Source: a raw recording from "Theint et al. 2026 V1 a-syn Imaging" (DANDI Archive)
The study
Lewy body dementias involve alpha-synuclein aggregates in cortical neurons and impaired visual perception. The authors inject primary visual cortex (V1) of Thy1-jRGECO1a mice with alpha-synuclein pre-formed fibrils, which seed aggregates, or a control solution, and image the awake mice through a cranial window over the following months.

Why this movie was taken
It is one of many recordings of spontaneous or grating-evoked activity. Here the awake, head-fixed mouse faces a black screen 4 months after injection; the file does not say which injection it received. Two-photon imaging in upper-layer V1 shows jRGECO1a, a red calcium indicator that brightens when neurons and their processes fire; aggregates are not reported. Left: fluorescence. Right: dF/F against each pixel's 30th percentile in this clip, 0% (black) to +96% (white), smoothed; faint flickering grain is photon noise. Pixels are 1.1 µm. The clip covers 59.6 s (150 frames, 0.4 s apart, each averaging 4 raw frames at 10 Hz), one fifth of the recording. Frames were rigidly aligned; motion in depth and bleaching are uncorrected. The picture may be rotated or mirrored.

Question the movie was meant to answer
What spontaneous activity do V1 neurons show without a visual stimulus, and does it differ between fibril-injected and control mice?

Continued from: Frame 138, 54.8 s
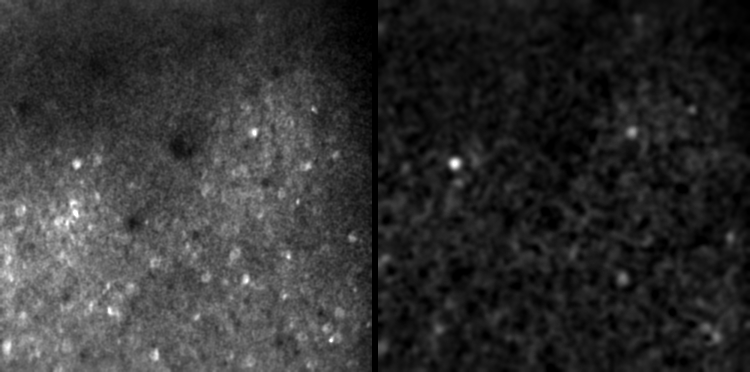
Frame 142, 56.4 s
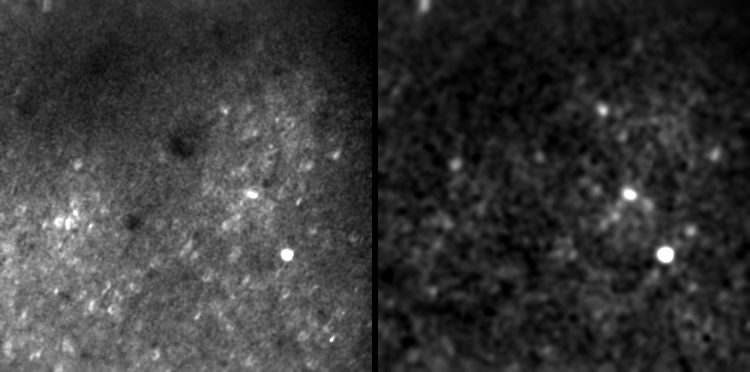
Firing passes quickly through separate neurons and then builds to an intense burst beyond the two vessels, away from the densely labelled side. The dominant 54.8 s neuron has lost most of its signal by 55.2 s, then returns to a moderate level by 56.0 s. At 55.2 s a weakly raised neuron across the tissue peaks with one in the bright cluster and another below it. All three have dimmed by 56.0 s, as after brief bursts.

At 56.0 s a different neuron is moderately raised, and by 56.4 s it is the brightest cell in the field. Its soma was already in plane at 54.8 s, so added spikes and accumulating calcium explain this better than defocus. A second neuron also brightens sharply, with smaller sources and a diffuse patch beside it; these could be active dendrites, neighbouring cells or shared local input.

That second source is less certain: it was not evident before, and many somata and the compact corner spot now look streaked. The tissue-wide signal reaches about 16%, the highest so far, strongest around these neurons but almost as high in poorly labelled tissue. The brain has probably shifted, perhaps because the mouse moved, so movement-linked arousal and artefact cannot be separated here.

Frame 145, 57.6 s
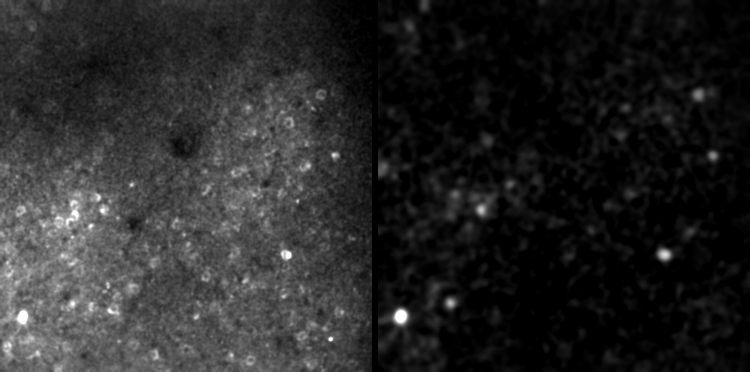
The burst beyond the two vessels lasts about a second, during the strongest tissue-wide rise of the clip, and firing then reappears on the densely labelled side. The leading neuron stays intense through 57.2 s, so it probably kept spiking rather than firing one brief burst. By 57.6 s it has dimmed but shows a clear ring in plane, as expected when spiking stops and calcium is cleared. A smaller source beside it strengthens at 57.2 s and is gone one frame later, too late to be a simple echo of the leader's onset.

At 57.6 s a neuron on the densely labelled side rises from near baseline to the brightest in the field, with weaker activity in a nearby cell and the bright cluster.

The diffuse signal peaks at about 18% at 56.8 s, when poorly labelled tissue is raised at least as much as labelled tissue, then collapses to about 3% at 57.6 s as somata turn from streaks back into sharp rings. The brain has probably settled, so motion likely contributed to the broad rise, though a movement-linked surge of input could coincide with it. The second 56.4 s source stays bright through 57.2 s and then vanishes from raw fluorescence too, so its activity remains uncertain.

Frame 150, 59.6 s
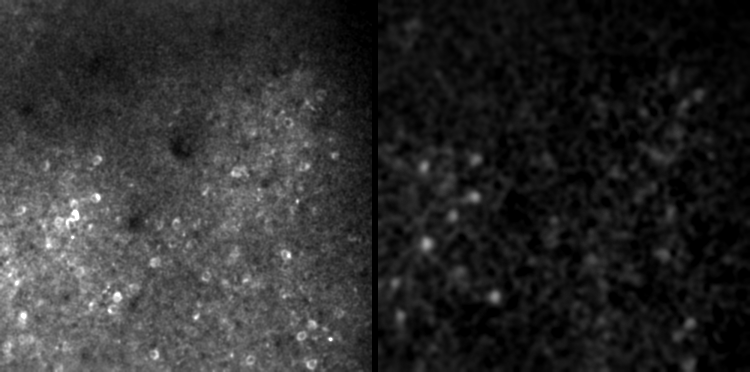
The episode on the densely labelled side winds down as its leading neuron stops spiking, and then firing restarts modestly in other cells. The leader stays intense through 58.0 s and is still strongly raised at 58.4 s, so it probably kept spiking; it then falls to a remnant within one frame. A bright-cluster neuron, next to the one active at 57.6 s, rises at 58.0 s and is quiet by 58.4 s.

At 58.8 s almost only the leader's remnant is left, and the tissue sits about 8% below baseline, the lowest point of the clip. At 59.2 s the leader rebounds by far more than the tissue around it, which fits a few renewed spikes, although refocusing could add to it.

Two separate neurons start weakly at 59.2 s and strengthen by 59.6 s, when the same cluster neuron rises again, suggesting modest new firing under shared input. However, the silence and recovery both reach poorly labelled tissue, and cells above the cluster and far across the field brighten as their rings sharpen, so focus probably contributes.

The clip ends with sparse, shifting activity; with the injection unknown, it cannot show a fibril effect.

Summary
Thy1 pyramidal neurons in awake V1 receive recurrent, thalamic and arousal-related input. When they spike, calcium enters and brightens jRGECO1a, which loses half its signal in about 0.11-0.18 s in V1 of these mice [PMC6181368]. In this clip the network fires sparsely, with short episodes separated by near-silence. The clip opens with two strong neurons on a tissue-wide rise; about half a dozen others follow at 0.4 s, and some fire again at 1.2-2.0 s. Stronger episodes follow at 5.2-5.6, 12.8-13.6, 17.6-19.2, 20.8-22.8, 27.2-28.0, 37.2-40.4, 41.6-43.2, 47.6-48.4 and 56.0-58.4 s. About two thirds of the strong somatic events last no more than two frames; the rest last 1.2-2.4 s, probably through continued spiking. Diffuse rises accompany most episodes and may reflect shared input, but most reach poorly labelled tissue as well. The largest, about 18% at 56.8 s, comes with probable brain motion. The tissue is quietest at 58.8 s, and also near 26.8, 34.8, 44.8, 46.8 and 54.0 s. Activity moves between separate cells without a visible travelling wave. Depth shifts and motion make diffuse changes and some weak sources uncertain.

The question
The movie answers this partly. It shows what spontaneous activity looks like in one mouse: brief, mostly asynchronous somatic events in a small fraction of visible cells, grouped into loose episodes, with weak neuropil signal. The best evidence is 0.4-2.0, 12.8-13.2, 37.2-40.4 and 47.6-48.4 s, where several somata remain in plane as their signal falls; 34.8-35.6 and 44.8 s show the near-silent state. It does not answer whether fibril-injected and control mice differ, because the injection is unknown and aggregates are not reported. Another clip of this mouse and one of a steadier mouse show tissue-wide fluctuations of similar size, but the injection is unknown there too. One minute, with focus changes and no record of running or pupil size, also cannot give reliable event rates or synchrony.

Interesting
1. One neuron above the bright cluster fires repeatedly (0.0, 5.2, 10.0-10.4, 16.4, 21.2, 22.4-22.8, 39.6-40.4 and 54.8 s), sometimes with a neuron across the larger vessel (5.2, 21.2, 23.6 and 54.8 s). They could belong to an ensemble with shared input. Confidence is low: their traces correlate only modestly (r about 0.35), many other distant pairs correlate more strongly, and all four joint events fall in blurred frames. Movement may activate both cells or shift them into the focal plane. Test the full recording's motion-corrected traces against time-shuffled data, with running and pupil size, then look for the same pair in later sessions.

2. Neuropil on the densely labelled side rises at 12.8 s while poorly labelled tissue stays low; four neurons that are then only partly raised, one of them across the tissue, fire strongly at 13.2 s. Regional synaptic input may recruit cells there. Confidence is low to moderate, from one clear case; at 47.2 s a similar early rise also reaches poorly labelled tissue. Test with faster volumetric imaging, a calcium-independent reference label, and axonal or glutamate imaging.

3. A compact corner spot stays bright with little dF/F throughout. It could be lipofuscin or indicator trapped in lysosomes, where jRGECO1a accumulates in these lines [PMC6181368], rather than an active cell. Confidence that it is not firing is moderate; its identity is a guess. Test with emission spectra and lysosomal staining, including unlabelled littermates.

